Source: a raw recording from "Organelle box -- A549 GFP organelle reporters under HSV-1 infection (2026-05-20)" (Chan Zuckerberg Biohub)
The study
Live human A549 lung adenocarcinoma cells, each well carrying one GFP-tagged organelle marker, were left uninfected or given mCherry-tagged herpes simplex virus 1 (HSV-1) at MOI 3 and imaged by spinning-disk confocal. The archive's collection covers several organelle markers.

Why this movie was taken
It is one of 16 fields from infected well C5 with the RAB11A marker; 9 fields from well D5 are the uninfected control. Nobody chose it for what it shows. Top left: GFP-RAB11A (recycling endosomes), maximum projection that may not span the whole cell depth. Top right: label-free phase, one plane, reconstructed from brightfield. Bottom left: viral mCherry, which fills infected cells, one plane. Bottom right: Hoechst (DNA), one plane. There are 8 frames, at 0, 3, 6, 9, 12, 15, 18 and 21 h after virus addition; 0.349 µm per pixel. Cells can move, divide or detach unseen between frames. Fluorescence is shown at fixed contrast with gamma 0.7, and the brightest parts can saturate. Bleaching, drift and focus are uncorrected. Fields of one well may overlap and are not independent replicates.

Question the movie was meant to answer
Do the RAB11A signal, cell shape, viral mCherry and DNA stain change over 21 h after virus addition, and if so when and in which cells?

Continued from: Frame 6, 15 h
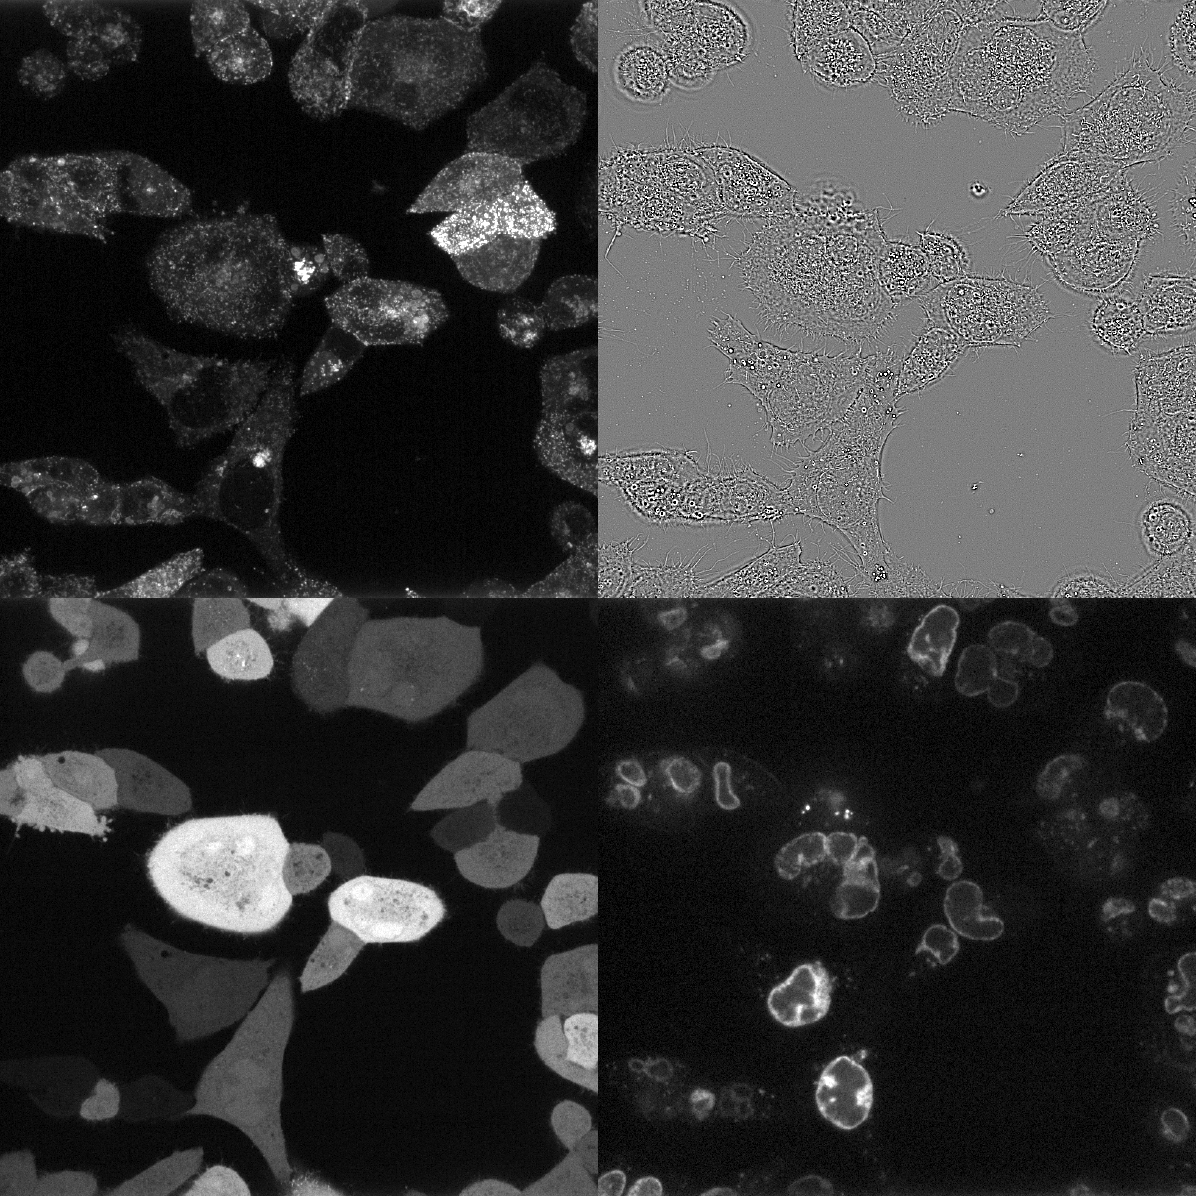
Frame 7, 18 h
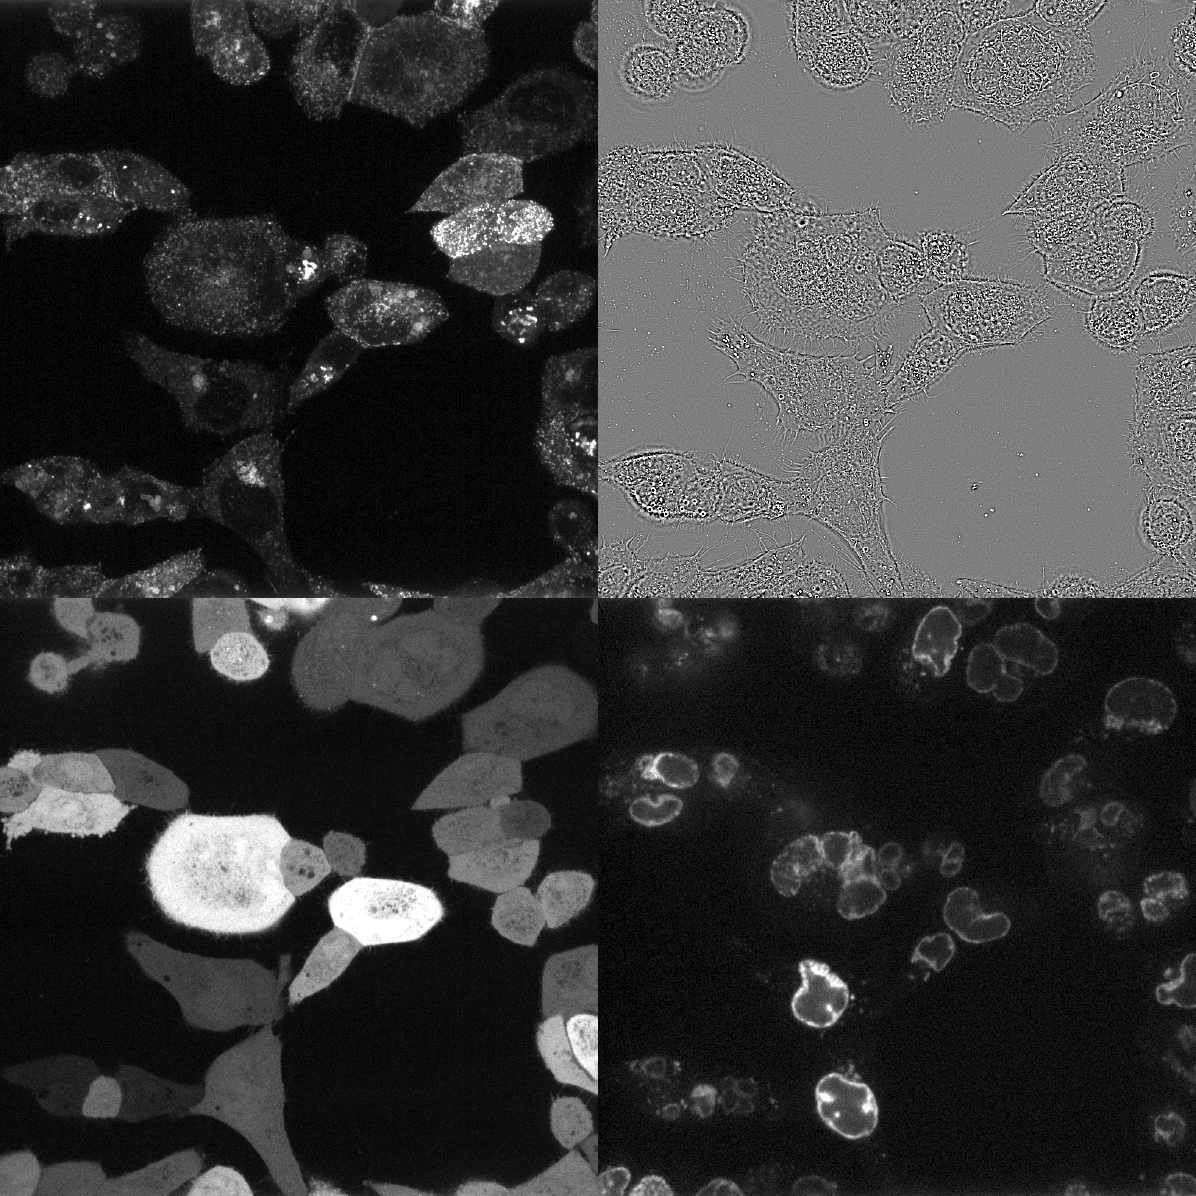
The late-starting infections are now catching up. The left cell of the RAB11A-bright pair, dim at 15 h, approaches its infected neighbour in mCherry, while its partner stays dimmer. The isolated round cell to their lower right also brightens sharply. The spindle cell is largely saturated, so further accumulation there cannot be judged; the mass is close to saturation, but mCherry enrichment over its nuclei is still visible.

RAB11A clustering continues. The upper smooth-nucleus cell gains a distinct cluster beside its nucleus, the small cell below the spindle cell keeps its coarse spots, and the lower smooth-nucleus cell's compact spot becomes a looser cap on its nucleus. This suggests recycling membranes are still being rearranged, probably through altered trafficking, while the mass remains finely scattered.

Nuclei keep changing shape and size. The spread upper-right cell's nucleus, already rim-like, widens from about 380 to 460 µm² in this one plane, consistent with the nuclear swelling seen in other HSV-1-infected cells [PMC6832731]. The upper smooth nucleus becomes pear-shaped with a scalloped chromatin rim, and the lower cell withdraws its upper process, leaving an mCherry-positive strand.

The large probable fused cell and its left neighbour now have similar mCherry, but a RAB11A-lined border persists, so matching reporter levels alone do not show fusion. A similar RAB11A line marks a border between cells at the left.

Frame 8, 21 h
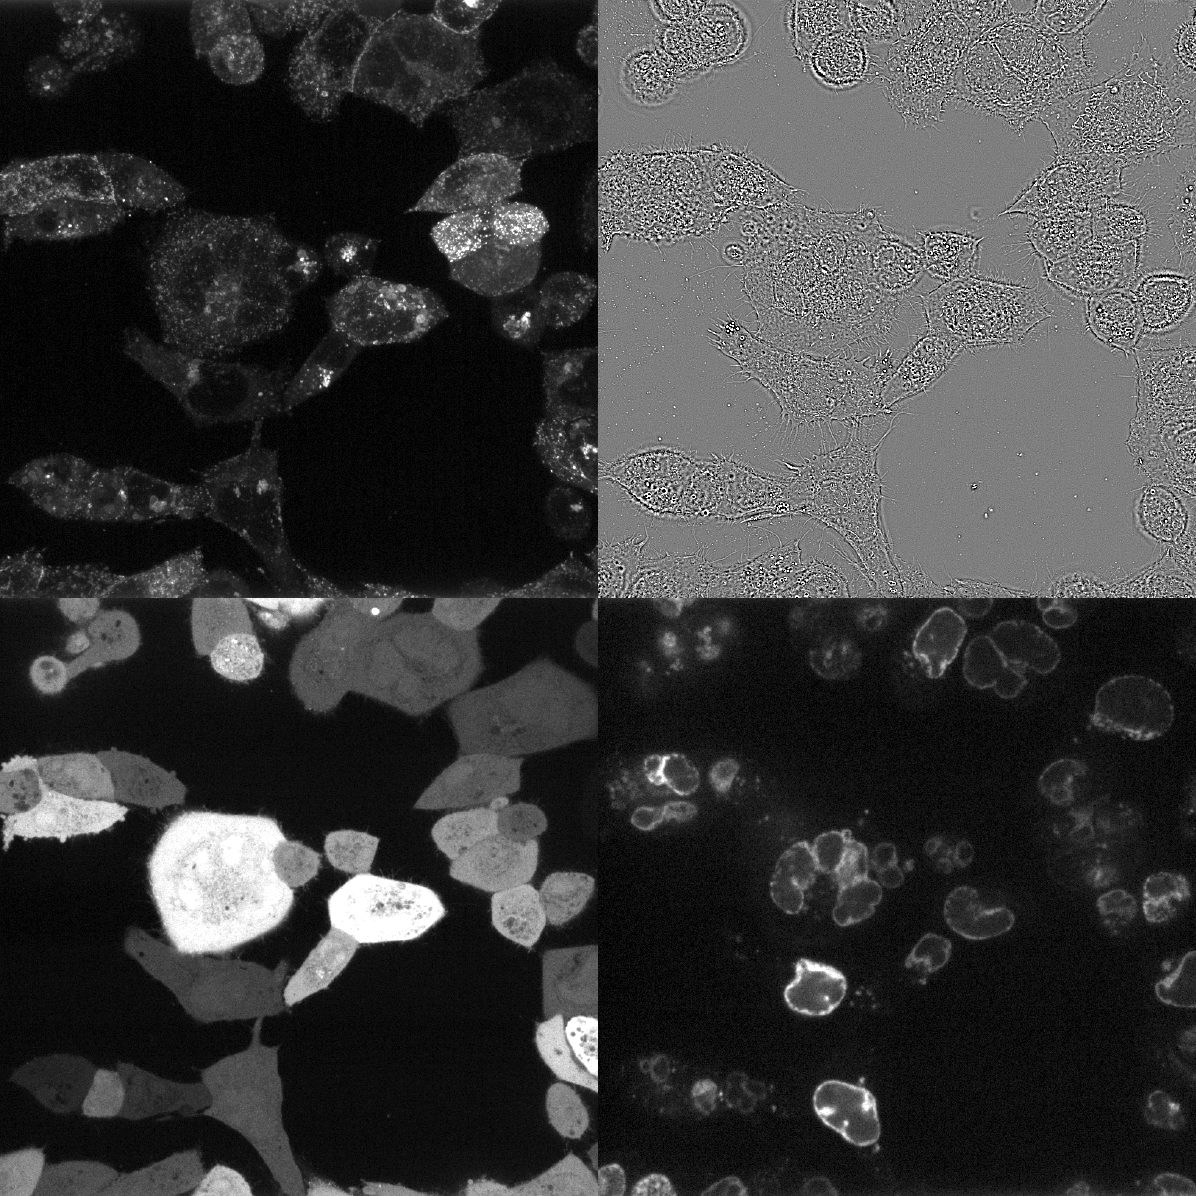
Infected cells now divide into those at a plateau and those still accumulating viral product. mCherry barely changes in both smooth-nucleus cells and the probable fused cell, whereas late starters such as the RAB11A-bright pair and the isolated round cell rise by about half. The mass has spread down to meet the upper smooth-nucleus cell, yet their mCherry levels remain sharply different, so contact alone has not caused fusion. mCherry stays enriched over the mass's nuclei. Both smooth nuclei keep chromatin rims while changing outline, the upper losing much of its pear shape, and the upper-right cell's nucleus has swollen further, to about 550 µm² in this plane. No cell visibly lyses in this interval.

RAB11A clusters remain dynamic while the total RAB11A signal continues to fall. The lower smooth-nucleus cell's cap shrinks to small separate patches, whereas the small cell below the spindle cell keeps compact spots, now beside bright mCherry spots. These could be viral proteins on recycling membranes or material in degradative bodies, though different focal planes prevent firm colocalisation.

The cell indenting the mass keeps its paired nuclei and nearly the same mCherry, but its RAB11A signal drops by more than half. Its neighbour has separated, almost doubled its mCherry and gained a RAB11A cluster, so two adjacent cells are changing in opposite directions.

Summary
RAB11A recycling endosomes return internalised membrane to the surface, while HSV-1 uses the nucleus to replicate and cytoplasmic membranes, including recycling ones, for envelopment [PMC8262985]. At 0 h, the cells formed spread epithelial bands with mostly punctate RAB11A. By 6 h, many had contracted and separated, as faint viral mCherry appeared in several, and neighbouring cells had probably fused into a multinucleate mass. At 9 h, expression rose steeply in that mass and a spindle cell, and Hoechst-poor areas opened in nuclei. By 12–15 h, mCherry had reached most cells and these areas had enlarged, leaving chromatin at the rim, probably as viral replication compartments merged; a second probable fusion occurred near the top. Some cells respread, and at least one nucleus about doubled in area in the imaged plane between 12 and 21 h. From 12 h, and in more cells from 15 h, RAB11A gathered into compact clusters, but stayed mostly finely scattered in the brightly infected mass. Total RAB11A signal fell by about 60% over 21 h. Late starters were still gaining mCherry at 21 h while other cells had levelled off. Infection was therefore asynchronous, with nuclear, reporter and membrane changes only loosely coupled. One rounded, mCherry-negative body fragmented at 15 h, but no tracked mCherry-positive cell clearly lysed.

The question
Largely answered. All four features change. Cell shape changes first: separation begins at 3 h and contraction is widespread at 6 h, including in cells without detectable mCherry. mCherry appears at 6 h, rises at 9–12 h, reaches most cells by 12 h and late starters by 15 h. Chromatin reorganisation is visible at 9 h and clear at 12–21 h, especially in the two large smooth nuclei, where Hoechst-poor areas reach about 60%. RAB11A changes are cell-specific: spots coarsen and the first clusters appear at 12 h, becoming commoner at 15–21 h, as the overall signal falls. Three uninfected fields instead spread to near confluence, divide, keep whole-looking nuclei and few compact RAB11A clusters, and hold or raise total RAB11A signal; a second infected field resembles this one. Contraction, chromatin rims, clustering and late RAB11A loss therefore go with infection. Much of the Hoechst dimming does not, because uninfected nuclei dim too. Falling RAB11A could reflect host shutoff, turnover or fewer cells in view, and early contraction under maximum projection may add to it. Only one well per condition was compared; three-hour gaps, projection and focus also limit tracking and RAB11A quantification.

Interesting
1. The two smooth nuclei reorganise at 9 h while mCherry is absent or faint, and their cells remain relatively dim at 21 h. Nuclear replication and reporter accumulation may be uncoupled. Simple dilution in large cells is a weak explanation, because the far brighter mass covers about twice their area. The timing is clear, the cause uncertain. Test: ICP8 staining or EdU labelling, with reporter measured per cell volume.

2. RAB11A forms lines along some cell borders, near the top from 15 h and at the left by 18 h. Recycling membranes might deliver viral glycoproteins or virions to contacts, but overlapping edges could also produce lines, and some uninfected cells show them too. Confidence is low. Test: three-dimensional imaging with gE and E-cadherin, comparing wild-type and gE-null virus.

3. Compact RAB11A clusters appear in moderately infected cells, yet not in the far brighter mass. A second infected field also gains them from 15 h, while uninfected fields keep few. Infection stage, cell geometry or organelle state may matter more than viral load. The link to infection is good, the mechanism unknown. Test: faster imaging with centrosome, LAMP1 and glycoprotein markers, against uninfected cells.

